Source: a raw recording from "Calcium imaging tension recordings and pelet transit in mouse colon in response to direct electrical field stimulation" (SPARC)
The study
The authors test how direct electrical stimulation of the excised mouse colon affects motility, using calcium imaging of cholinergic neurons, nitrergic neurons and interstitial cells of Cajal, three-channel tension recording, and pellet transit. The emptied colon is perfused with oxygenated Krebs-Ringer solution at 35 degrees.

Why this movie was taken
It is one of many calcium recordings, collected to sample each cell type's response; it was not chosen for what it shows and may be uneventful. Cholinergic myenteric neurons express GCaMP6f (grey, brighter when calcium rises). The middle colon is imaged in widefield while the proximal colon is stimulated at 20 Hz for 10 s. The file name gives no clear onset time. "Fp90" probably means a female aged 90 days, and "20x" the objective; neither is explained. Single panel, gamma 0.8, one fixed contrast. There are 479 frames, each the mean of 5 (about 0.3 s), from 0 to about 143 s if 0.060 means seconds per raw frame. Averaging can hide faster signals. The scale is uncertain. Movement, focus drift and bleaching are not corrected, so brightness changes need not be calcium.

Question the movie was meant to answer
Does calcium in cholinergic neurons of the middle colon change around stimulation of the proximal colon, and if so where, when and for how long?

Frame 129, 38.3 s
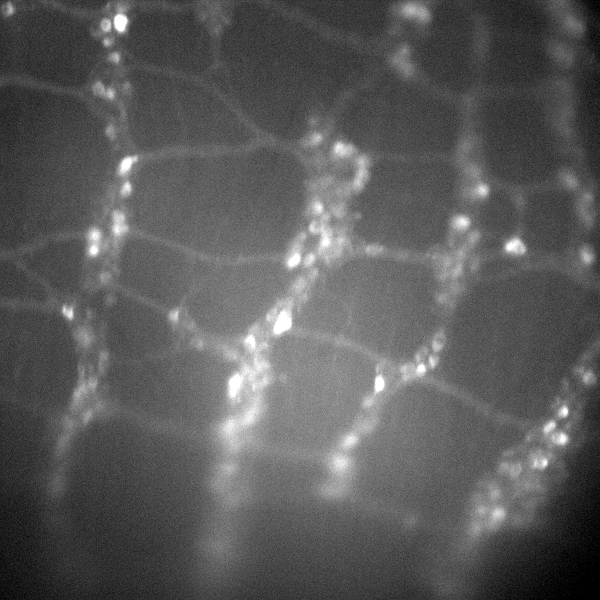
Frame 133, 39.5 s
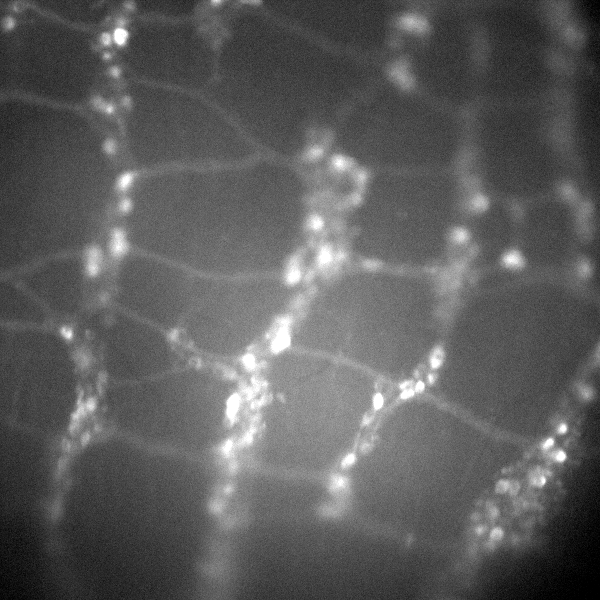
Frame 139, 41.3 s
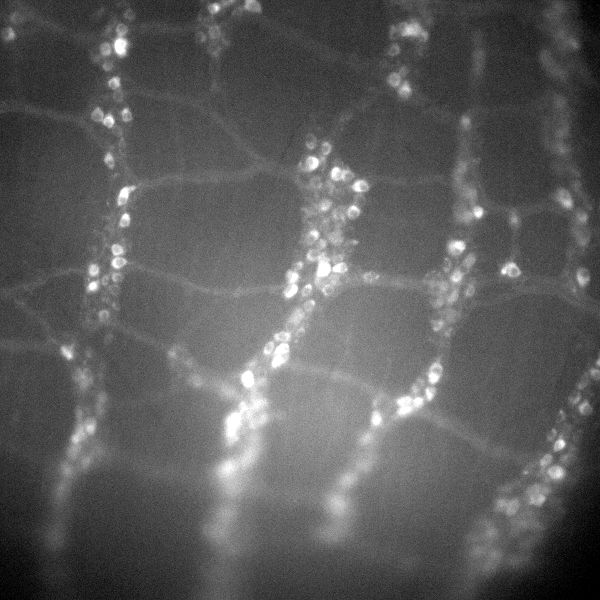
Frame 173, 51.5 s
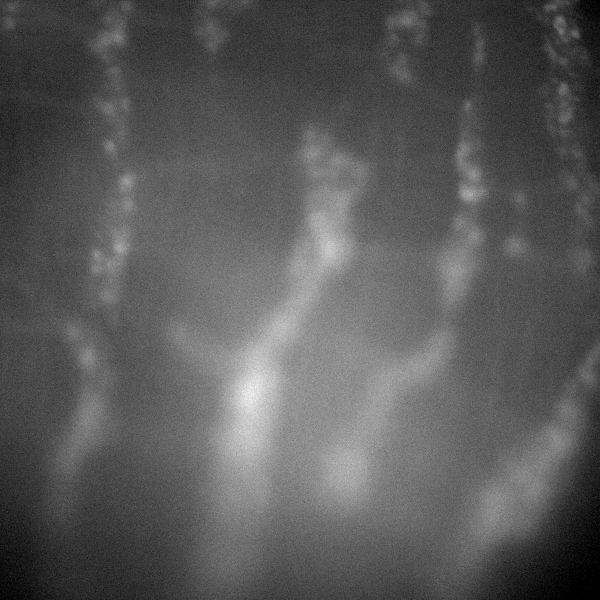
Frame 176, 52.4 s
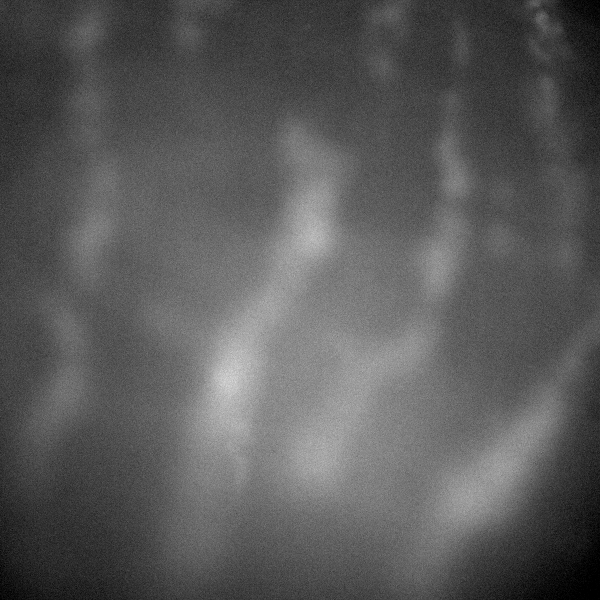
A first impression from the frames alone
Selected cholinergic neurons of the middle colon respond together, about as long as the proximal stimulus train. Neurons and strands brighten from about 37.1 s, strongly by 38.3 s, stay high to about 48.5 s and are clearly dimmer by 49.7 s. Intense rings sit beside much dimmer cells in similar focus, and the wall at 32.9 s, in a similar position, showed nothing comparable. The 11-12 s length fits a 10 s train plus sensor decay, and other colons recorded at the same labelled rate brighten near the same moment. Proximal stimulation therefore probably recruits a subset of cholinergic neurons here. Relay by descending interneurons, backfiring of orally projecting axons, and current spread remain possible. This is the direct answer to the question asked, so it is important though not unexpected.

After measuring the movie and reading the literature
Some gut neurons light up during upstream stimulation
When the upper part of a mouse colon is stimulated electrically for ten seconds, a minority of the acetylcholine-making nerve cells further down light up about when the stimulus should start and fade about when it should end, as the laboratory that probably made the recordings has already published.

First, what could not be tested. There is no stimulus trigger, no drug, no cut between the stimulated and imaged regions and no unstimulated recording. The movie can show that neurons light up; it cannot show how the signal reaches them.

The response itself is real. Cell contrast never exceeded 0.088 in the minute-fraction before the stimulus (frames 60-119), rose from frame 125 to 0.176, and fell most steeply at frame 164. I followed individual spots through wall movement. After subtracting local background, 27 of 193 clearly responded, or 23 of 143 when spots were chosen from a frame before the stimulus; a sham window gave none. An uncorrected count gave 76 of 193, but the background itself brightened by about 15%, through glare, focus or out-of-focus neurons and fibres, so I no longer use it. The spots include points on strands and are not a census of cells.

Timing needs correcting. The laboratory's probable paper describes 2-minute videos at 20 frames per second with 10 s of 20 Hz stimulation starting at 30 s. The 2,395 raw frames here match two minutes at that rate, so the supplied clock is probably a fifth too long. The cells then begin to brighten at about 31 s and fall from about 41 s, in keeping with the train and the published 0.88 s latency. The response decays meanwhile: 64-70% of the peak rise remains near the end of the train.

Onset repeats better than duration. All four other neuron movies rise near the same frame. The other cholinergic colon has only 6 of 79 responding spots, and in two nitrergic movies about a tenth of the peak is left by the end of the train. The interstitial-cell movie shows no step. Averaging five frames hides fast signals but cannot create this one; clipping distorts its size.

A response through the myenteric network is the likeliest route, but that rests on the paper: hexamethonium blocked the response to brushing the proximal mucosa, and 74.5% of early electrical responders also answered mechanical stimuli. Backfiring axons and current spread remain possible.

Nothing here is new. PMC11937701 reports a stimulation-locked response in a subpopulation of cholinergic neurons, in all 16 cases of proximal stimulation, and its Figure 7B caption describes such traces. Evoked responses to oral nerve stimulation were also studied in proximal colon (PMC8365335). An apparent quieting of the wall during the response is confounded by brightness and absent in the other cholinergic colon. This is an ordinary example of a published response.

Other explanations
1. Focus, movement or glare: accounts for part of the signal (background +15%; non-responders +14% briefly). As sole cause about 3%: 27 of 193 spots exceed local background, sham 0, onset precedes the focus shift, and five movies start together. It cannot be removed completely, because no focus-independent channel exists.

2. Antidromic backfiring of orally projecting axons: not excluded; strands brighten too. Main route about 18%; against it, in the paper, most early EFS responders also answer mechanical stimuli.

3. Direct current spread: not excluded. Electrodes were 3-5 mm apart near the colon end; the roughly 1 s latency depends on a nominal onset. About 7%.

4. Chance spontaneous motor complex: about 1%; 5 of 5 neuron movies start within 5 frames of each other.

Processing: averaging 5 raw frames blurs timing to 0.25-0.30 s and hides 20 Hz structure, but cannot create a sustained step in selected spots. Fixed contrast clips the brightest spots. Gamma was undone before measurement. No excerpting: nearly the whole 2-minute recording is present.

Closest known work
Nearest: PMC11937701 (opened, several long passages): same stimulus, region, reporter and result, from pooled raw recordings; hexamethonium tested on mucosal stimulation. Nothing in this observation is left as new. PMC8365335 (opened, passages): ChAT-GCaMP6f in mouse proximal colon, connectives stimulated 5-6 mm oral to the image, nicotinic and 5-HT3 transmission; differs in region, temperature (20-22 C) and stimulus. PMC4639702 (opened, passages): ChAT-GCaMP3 and nNOS-GCaMP3 during motor complexes evoked by mucosal stroking; differs in stimulus and sensor.

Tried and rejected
Registration by translation plus optical flow to frame 139 matched poorly before the stimulus (about 0.4; 0.15 late) and was dropped for patch tracking. One script failed on a library argument. Cumulative displacement can drift and was used only for general motion. The 39% raw responder count was withdrawn in favour of 14-16% after background subtraction and unbiased picking. A left-to-right onset trend (r = 0.36) is not claimed because onset detection depends on amplitude and focus. The statement that cells dim just before the wall contracts was withdrawn: the main movie's fall (frame 164) precedes its first motion above the pre-stimulus range (frame 180), but in other2 and other8 such motion starts at frame 150, during the train. Tracking stopped at frame 168 because the contraction defocuses the field.

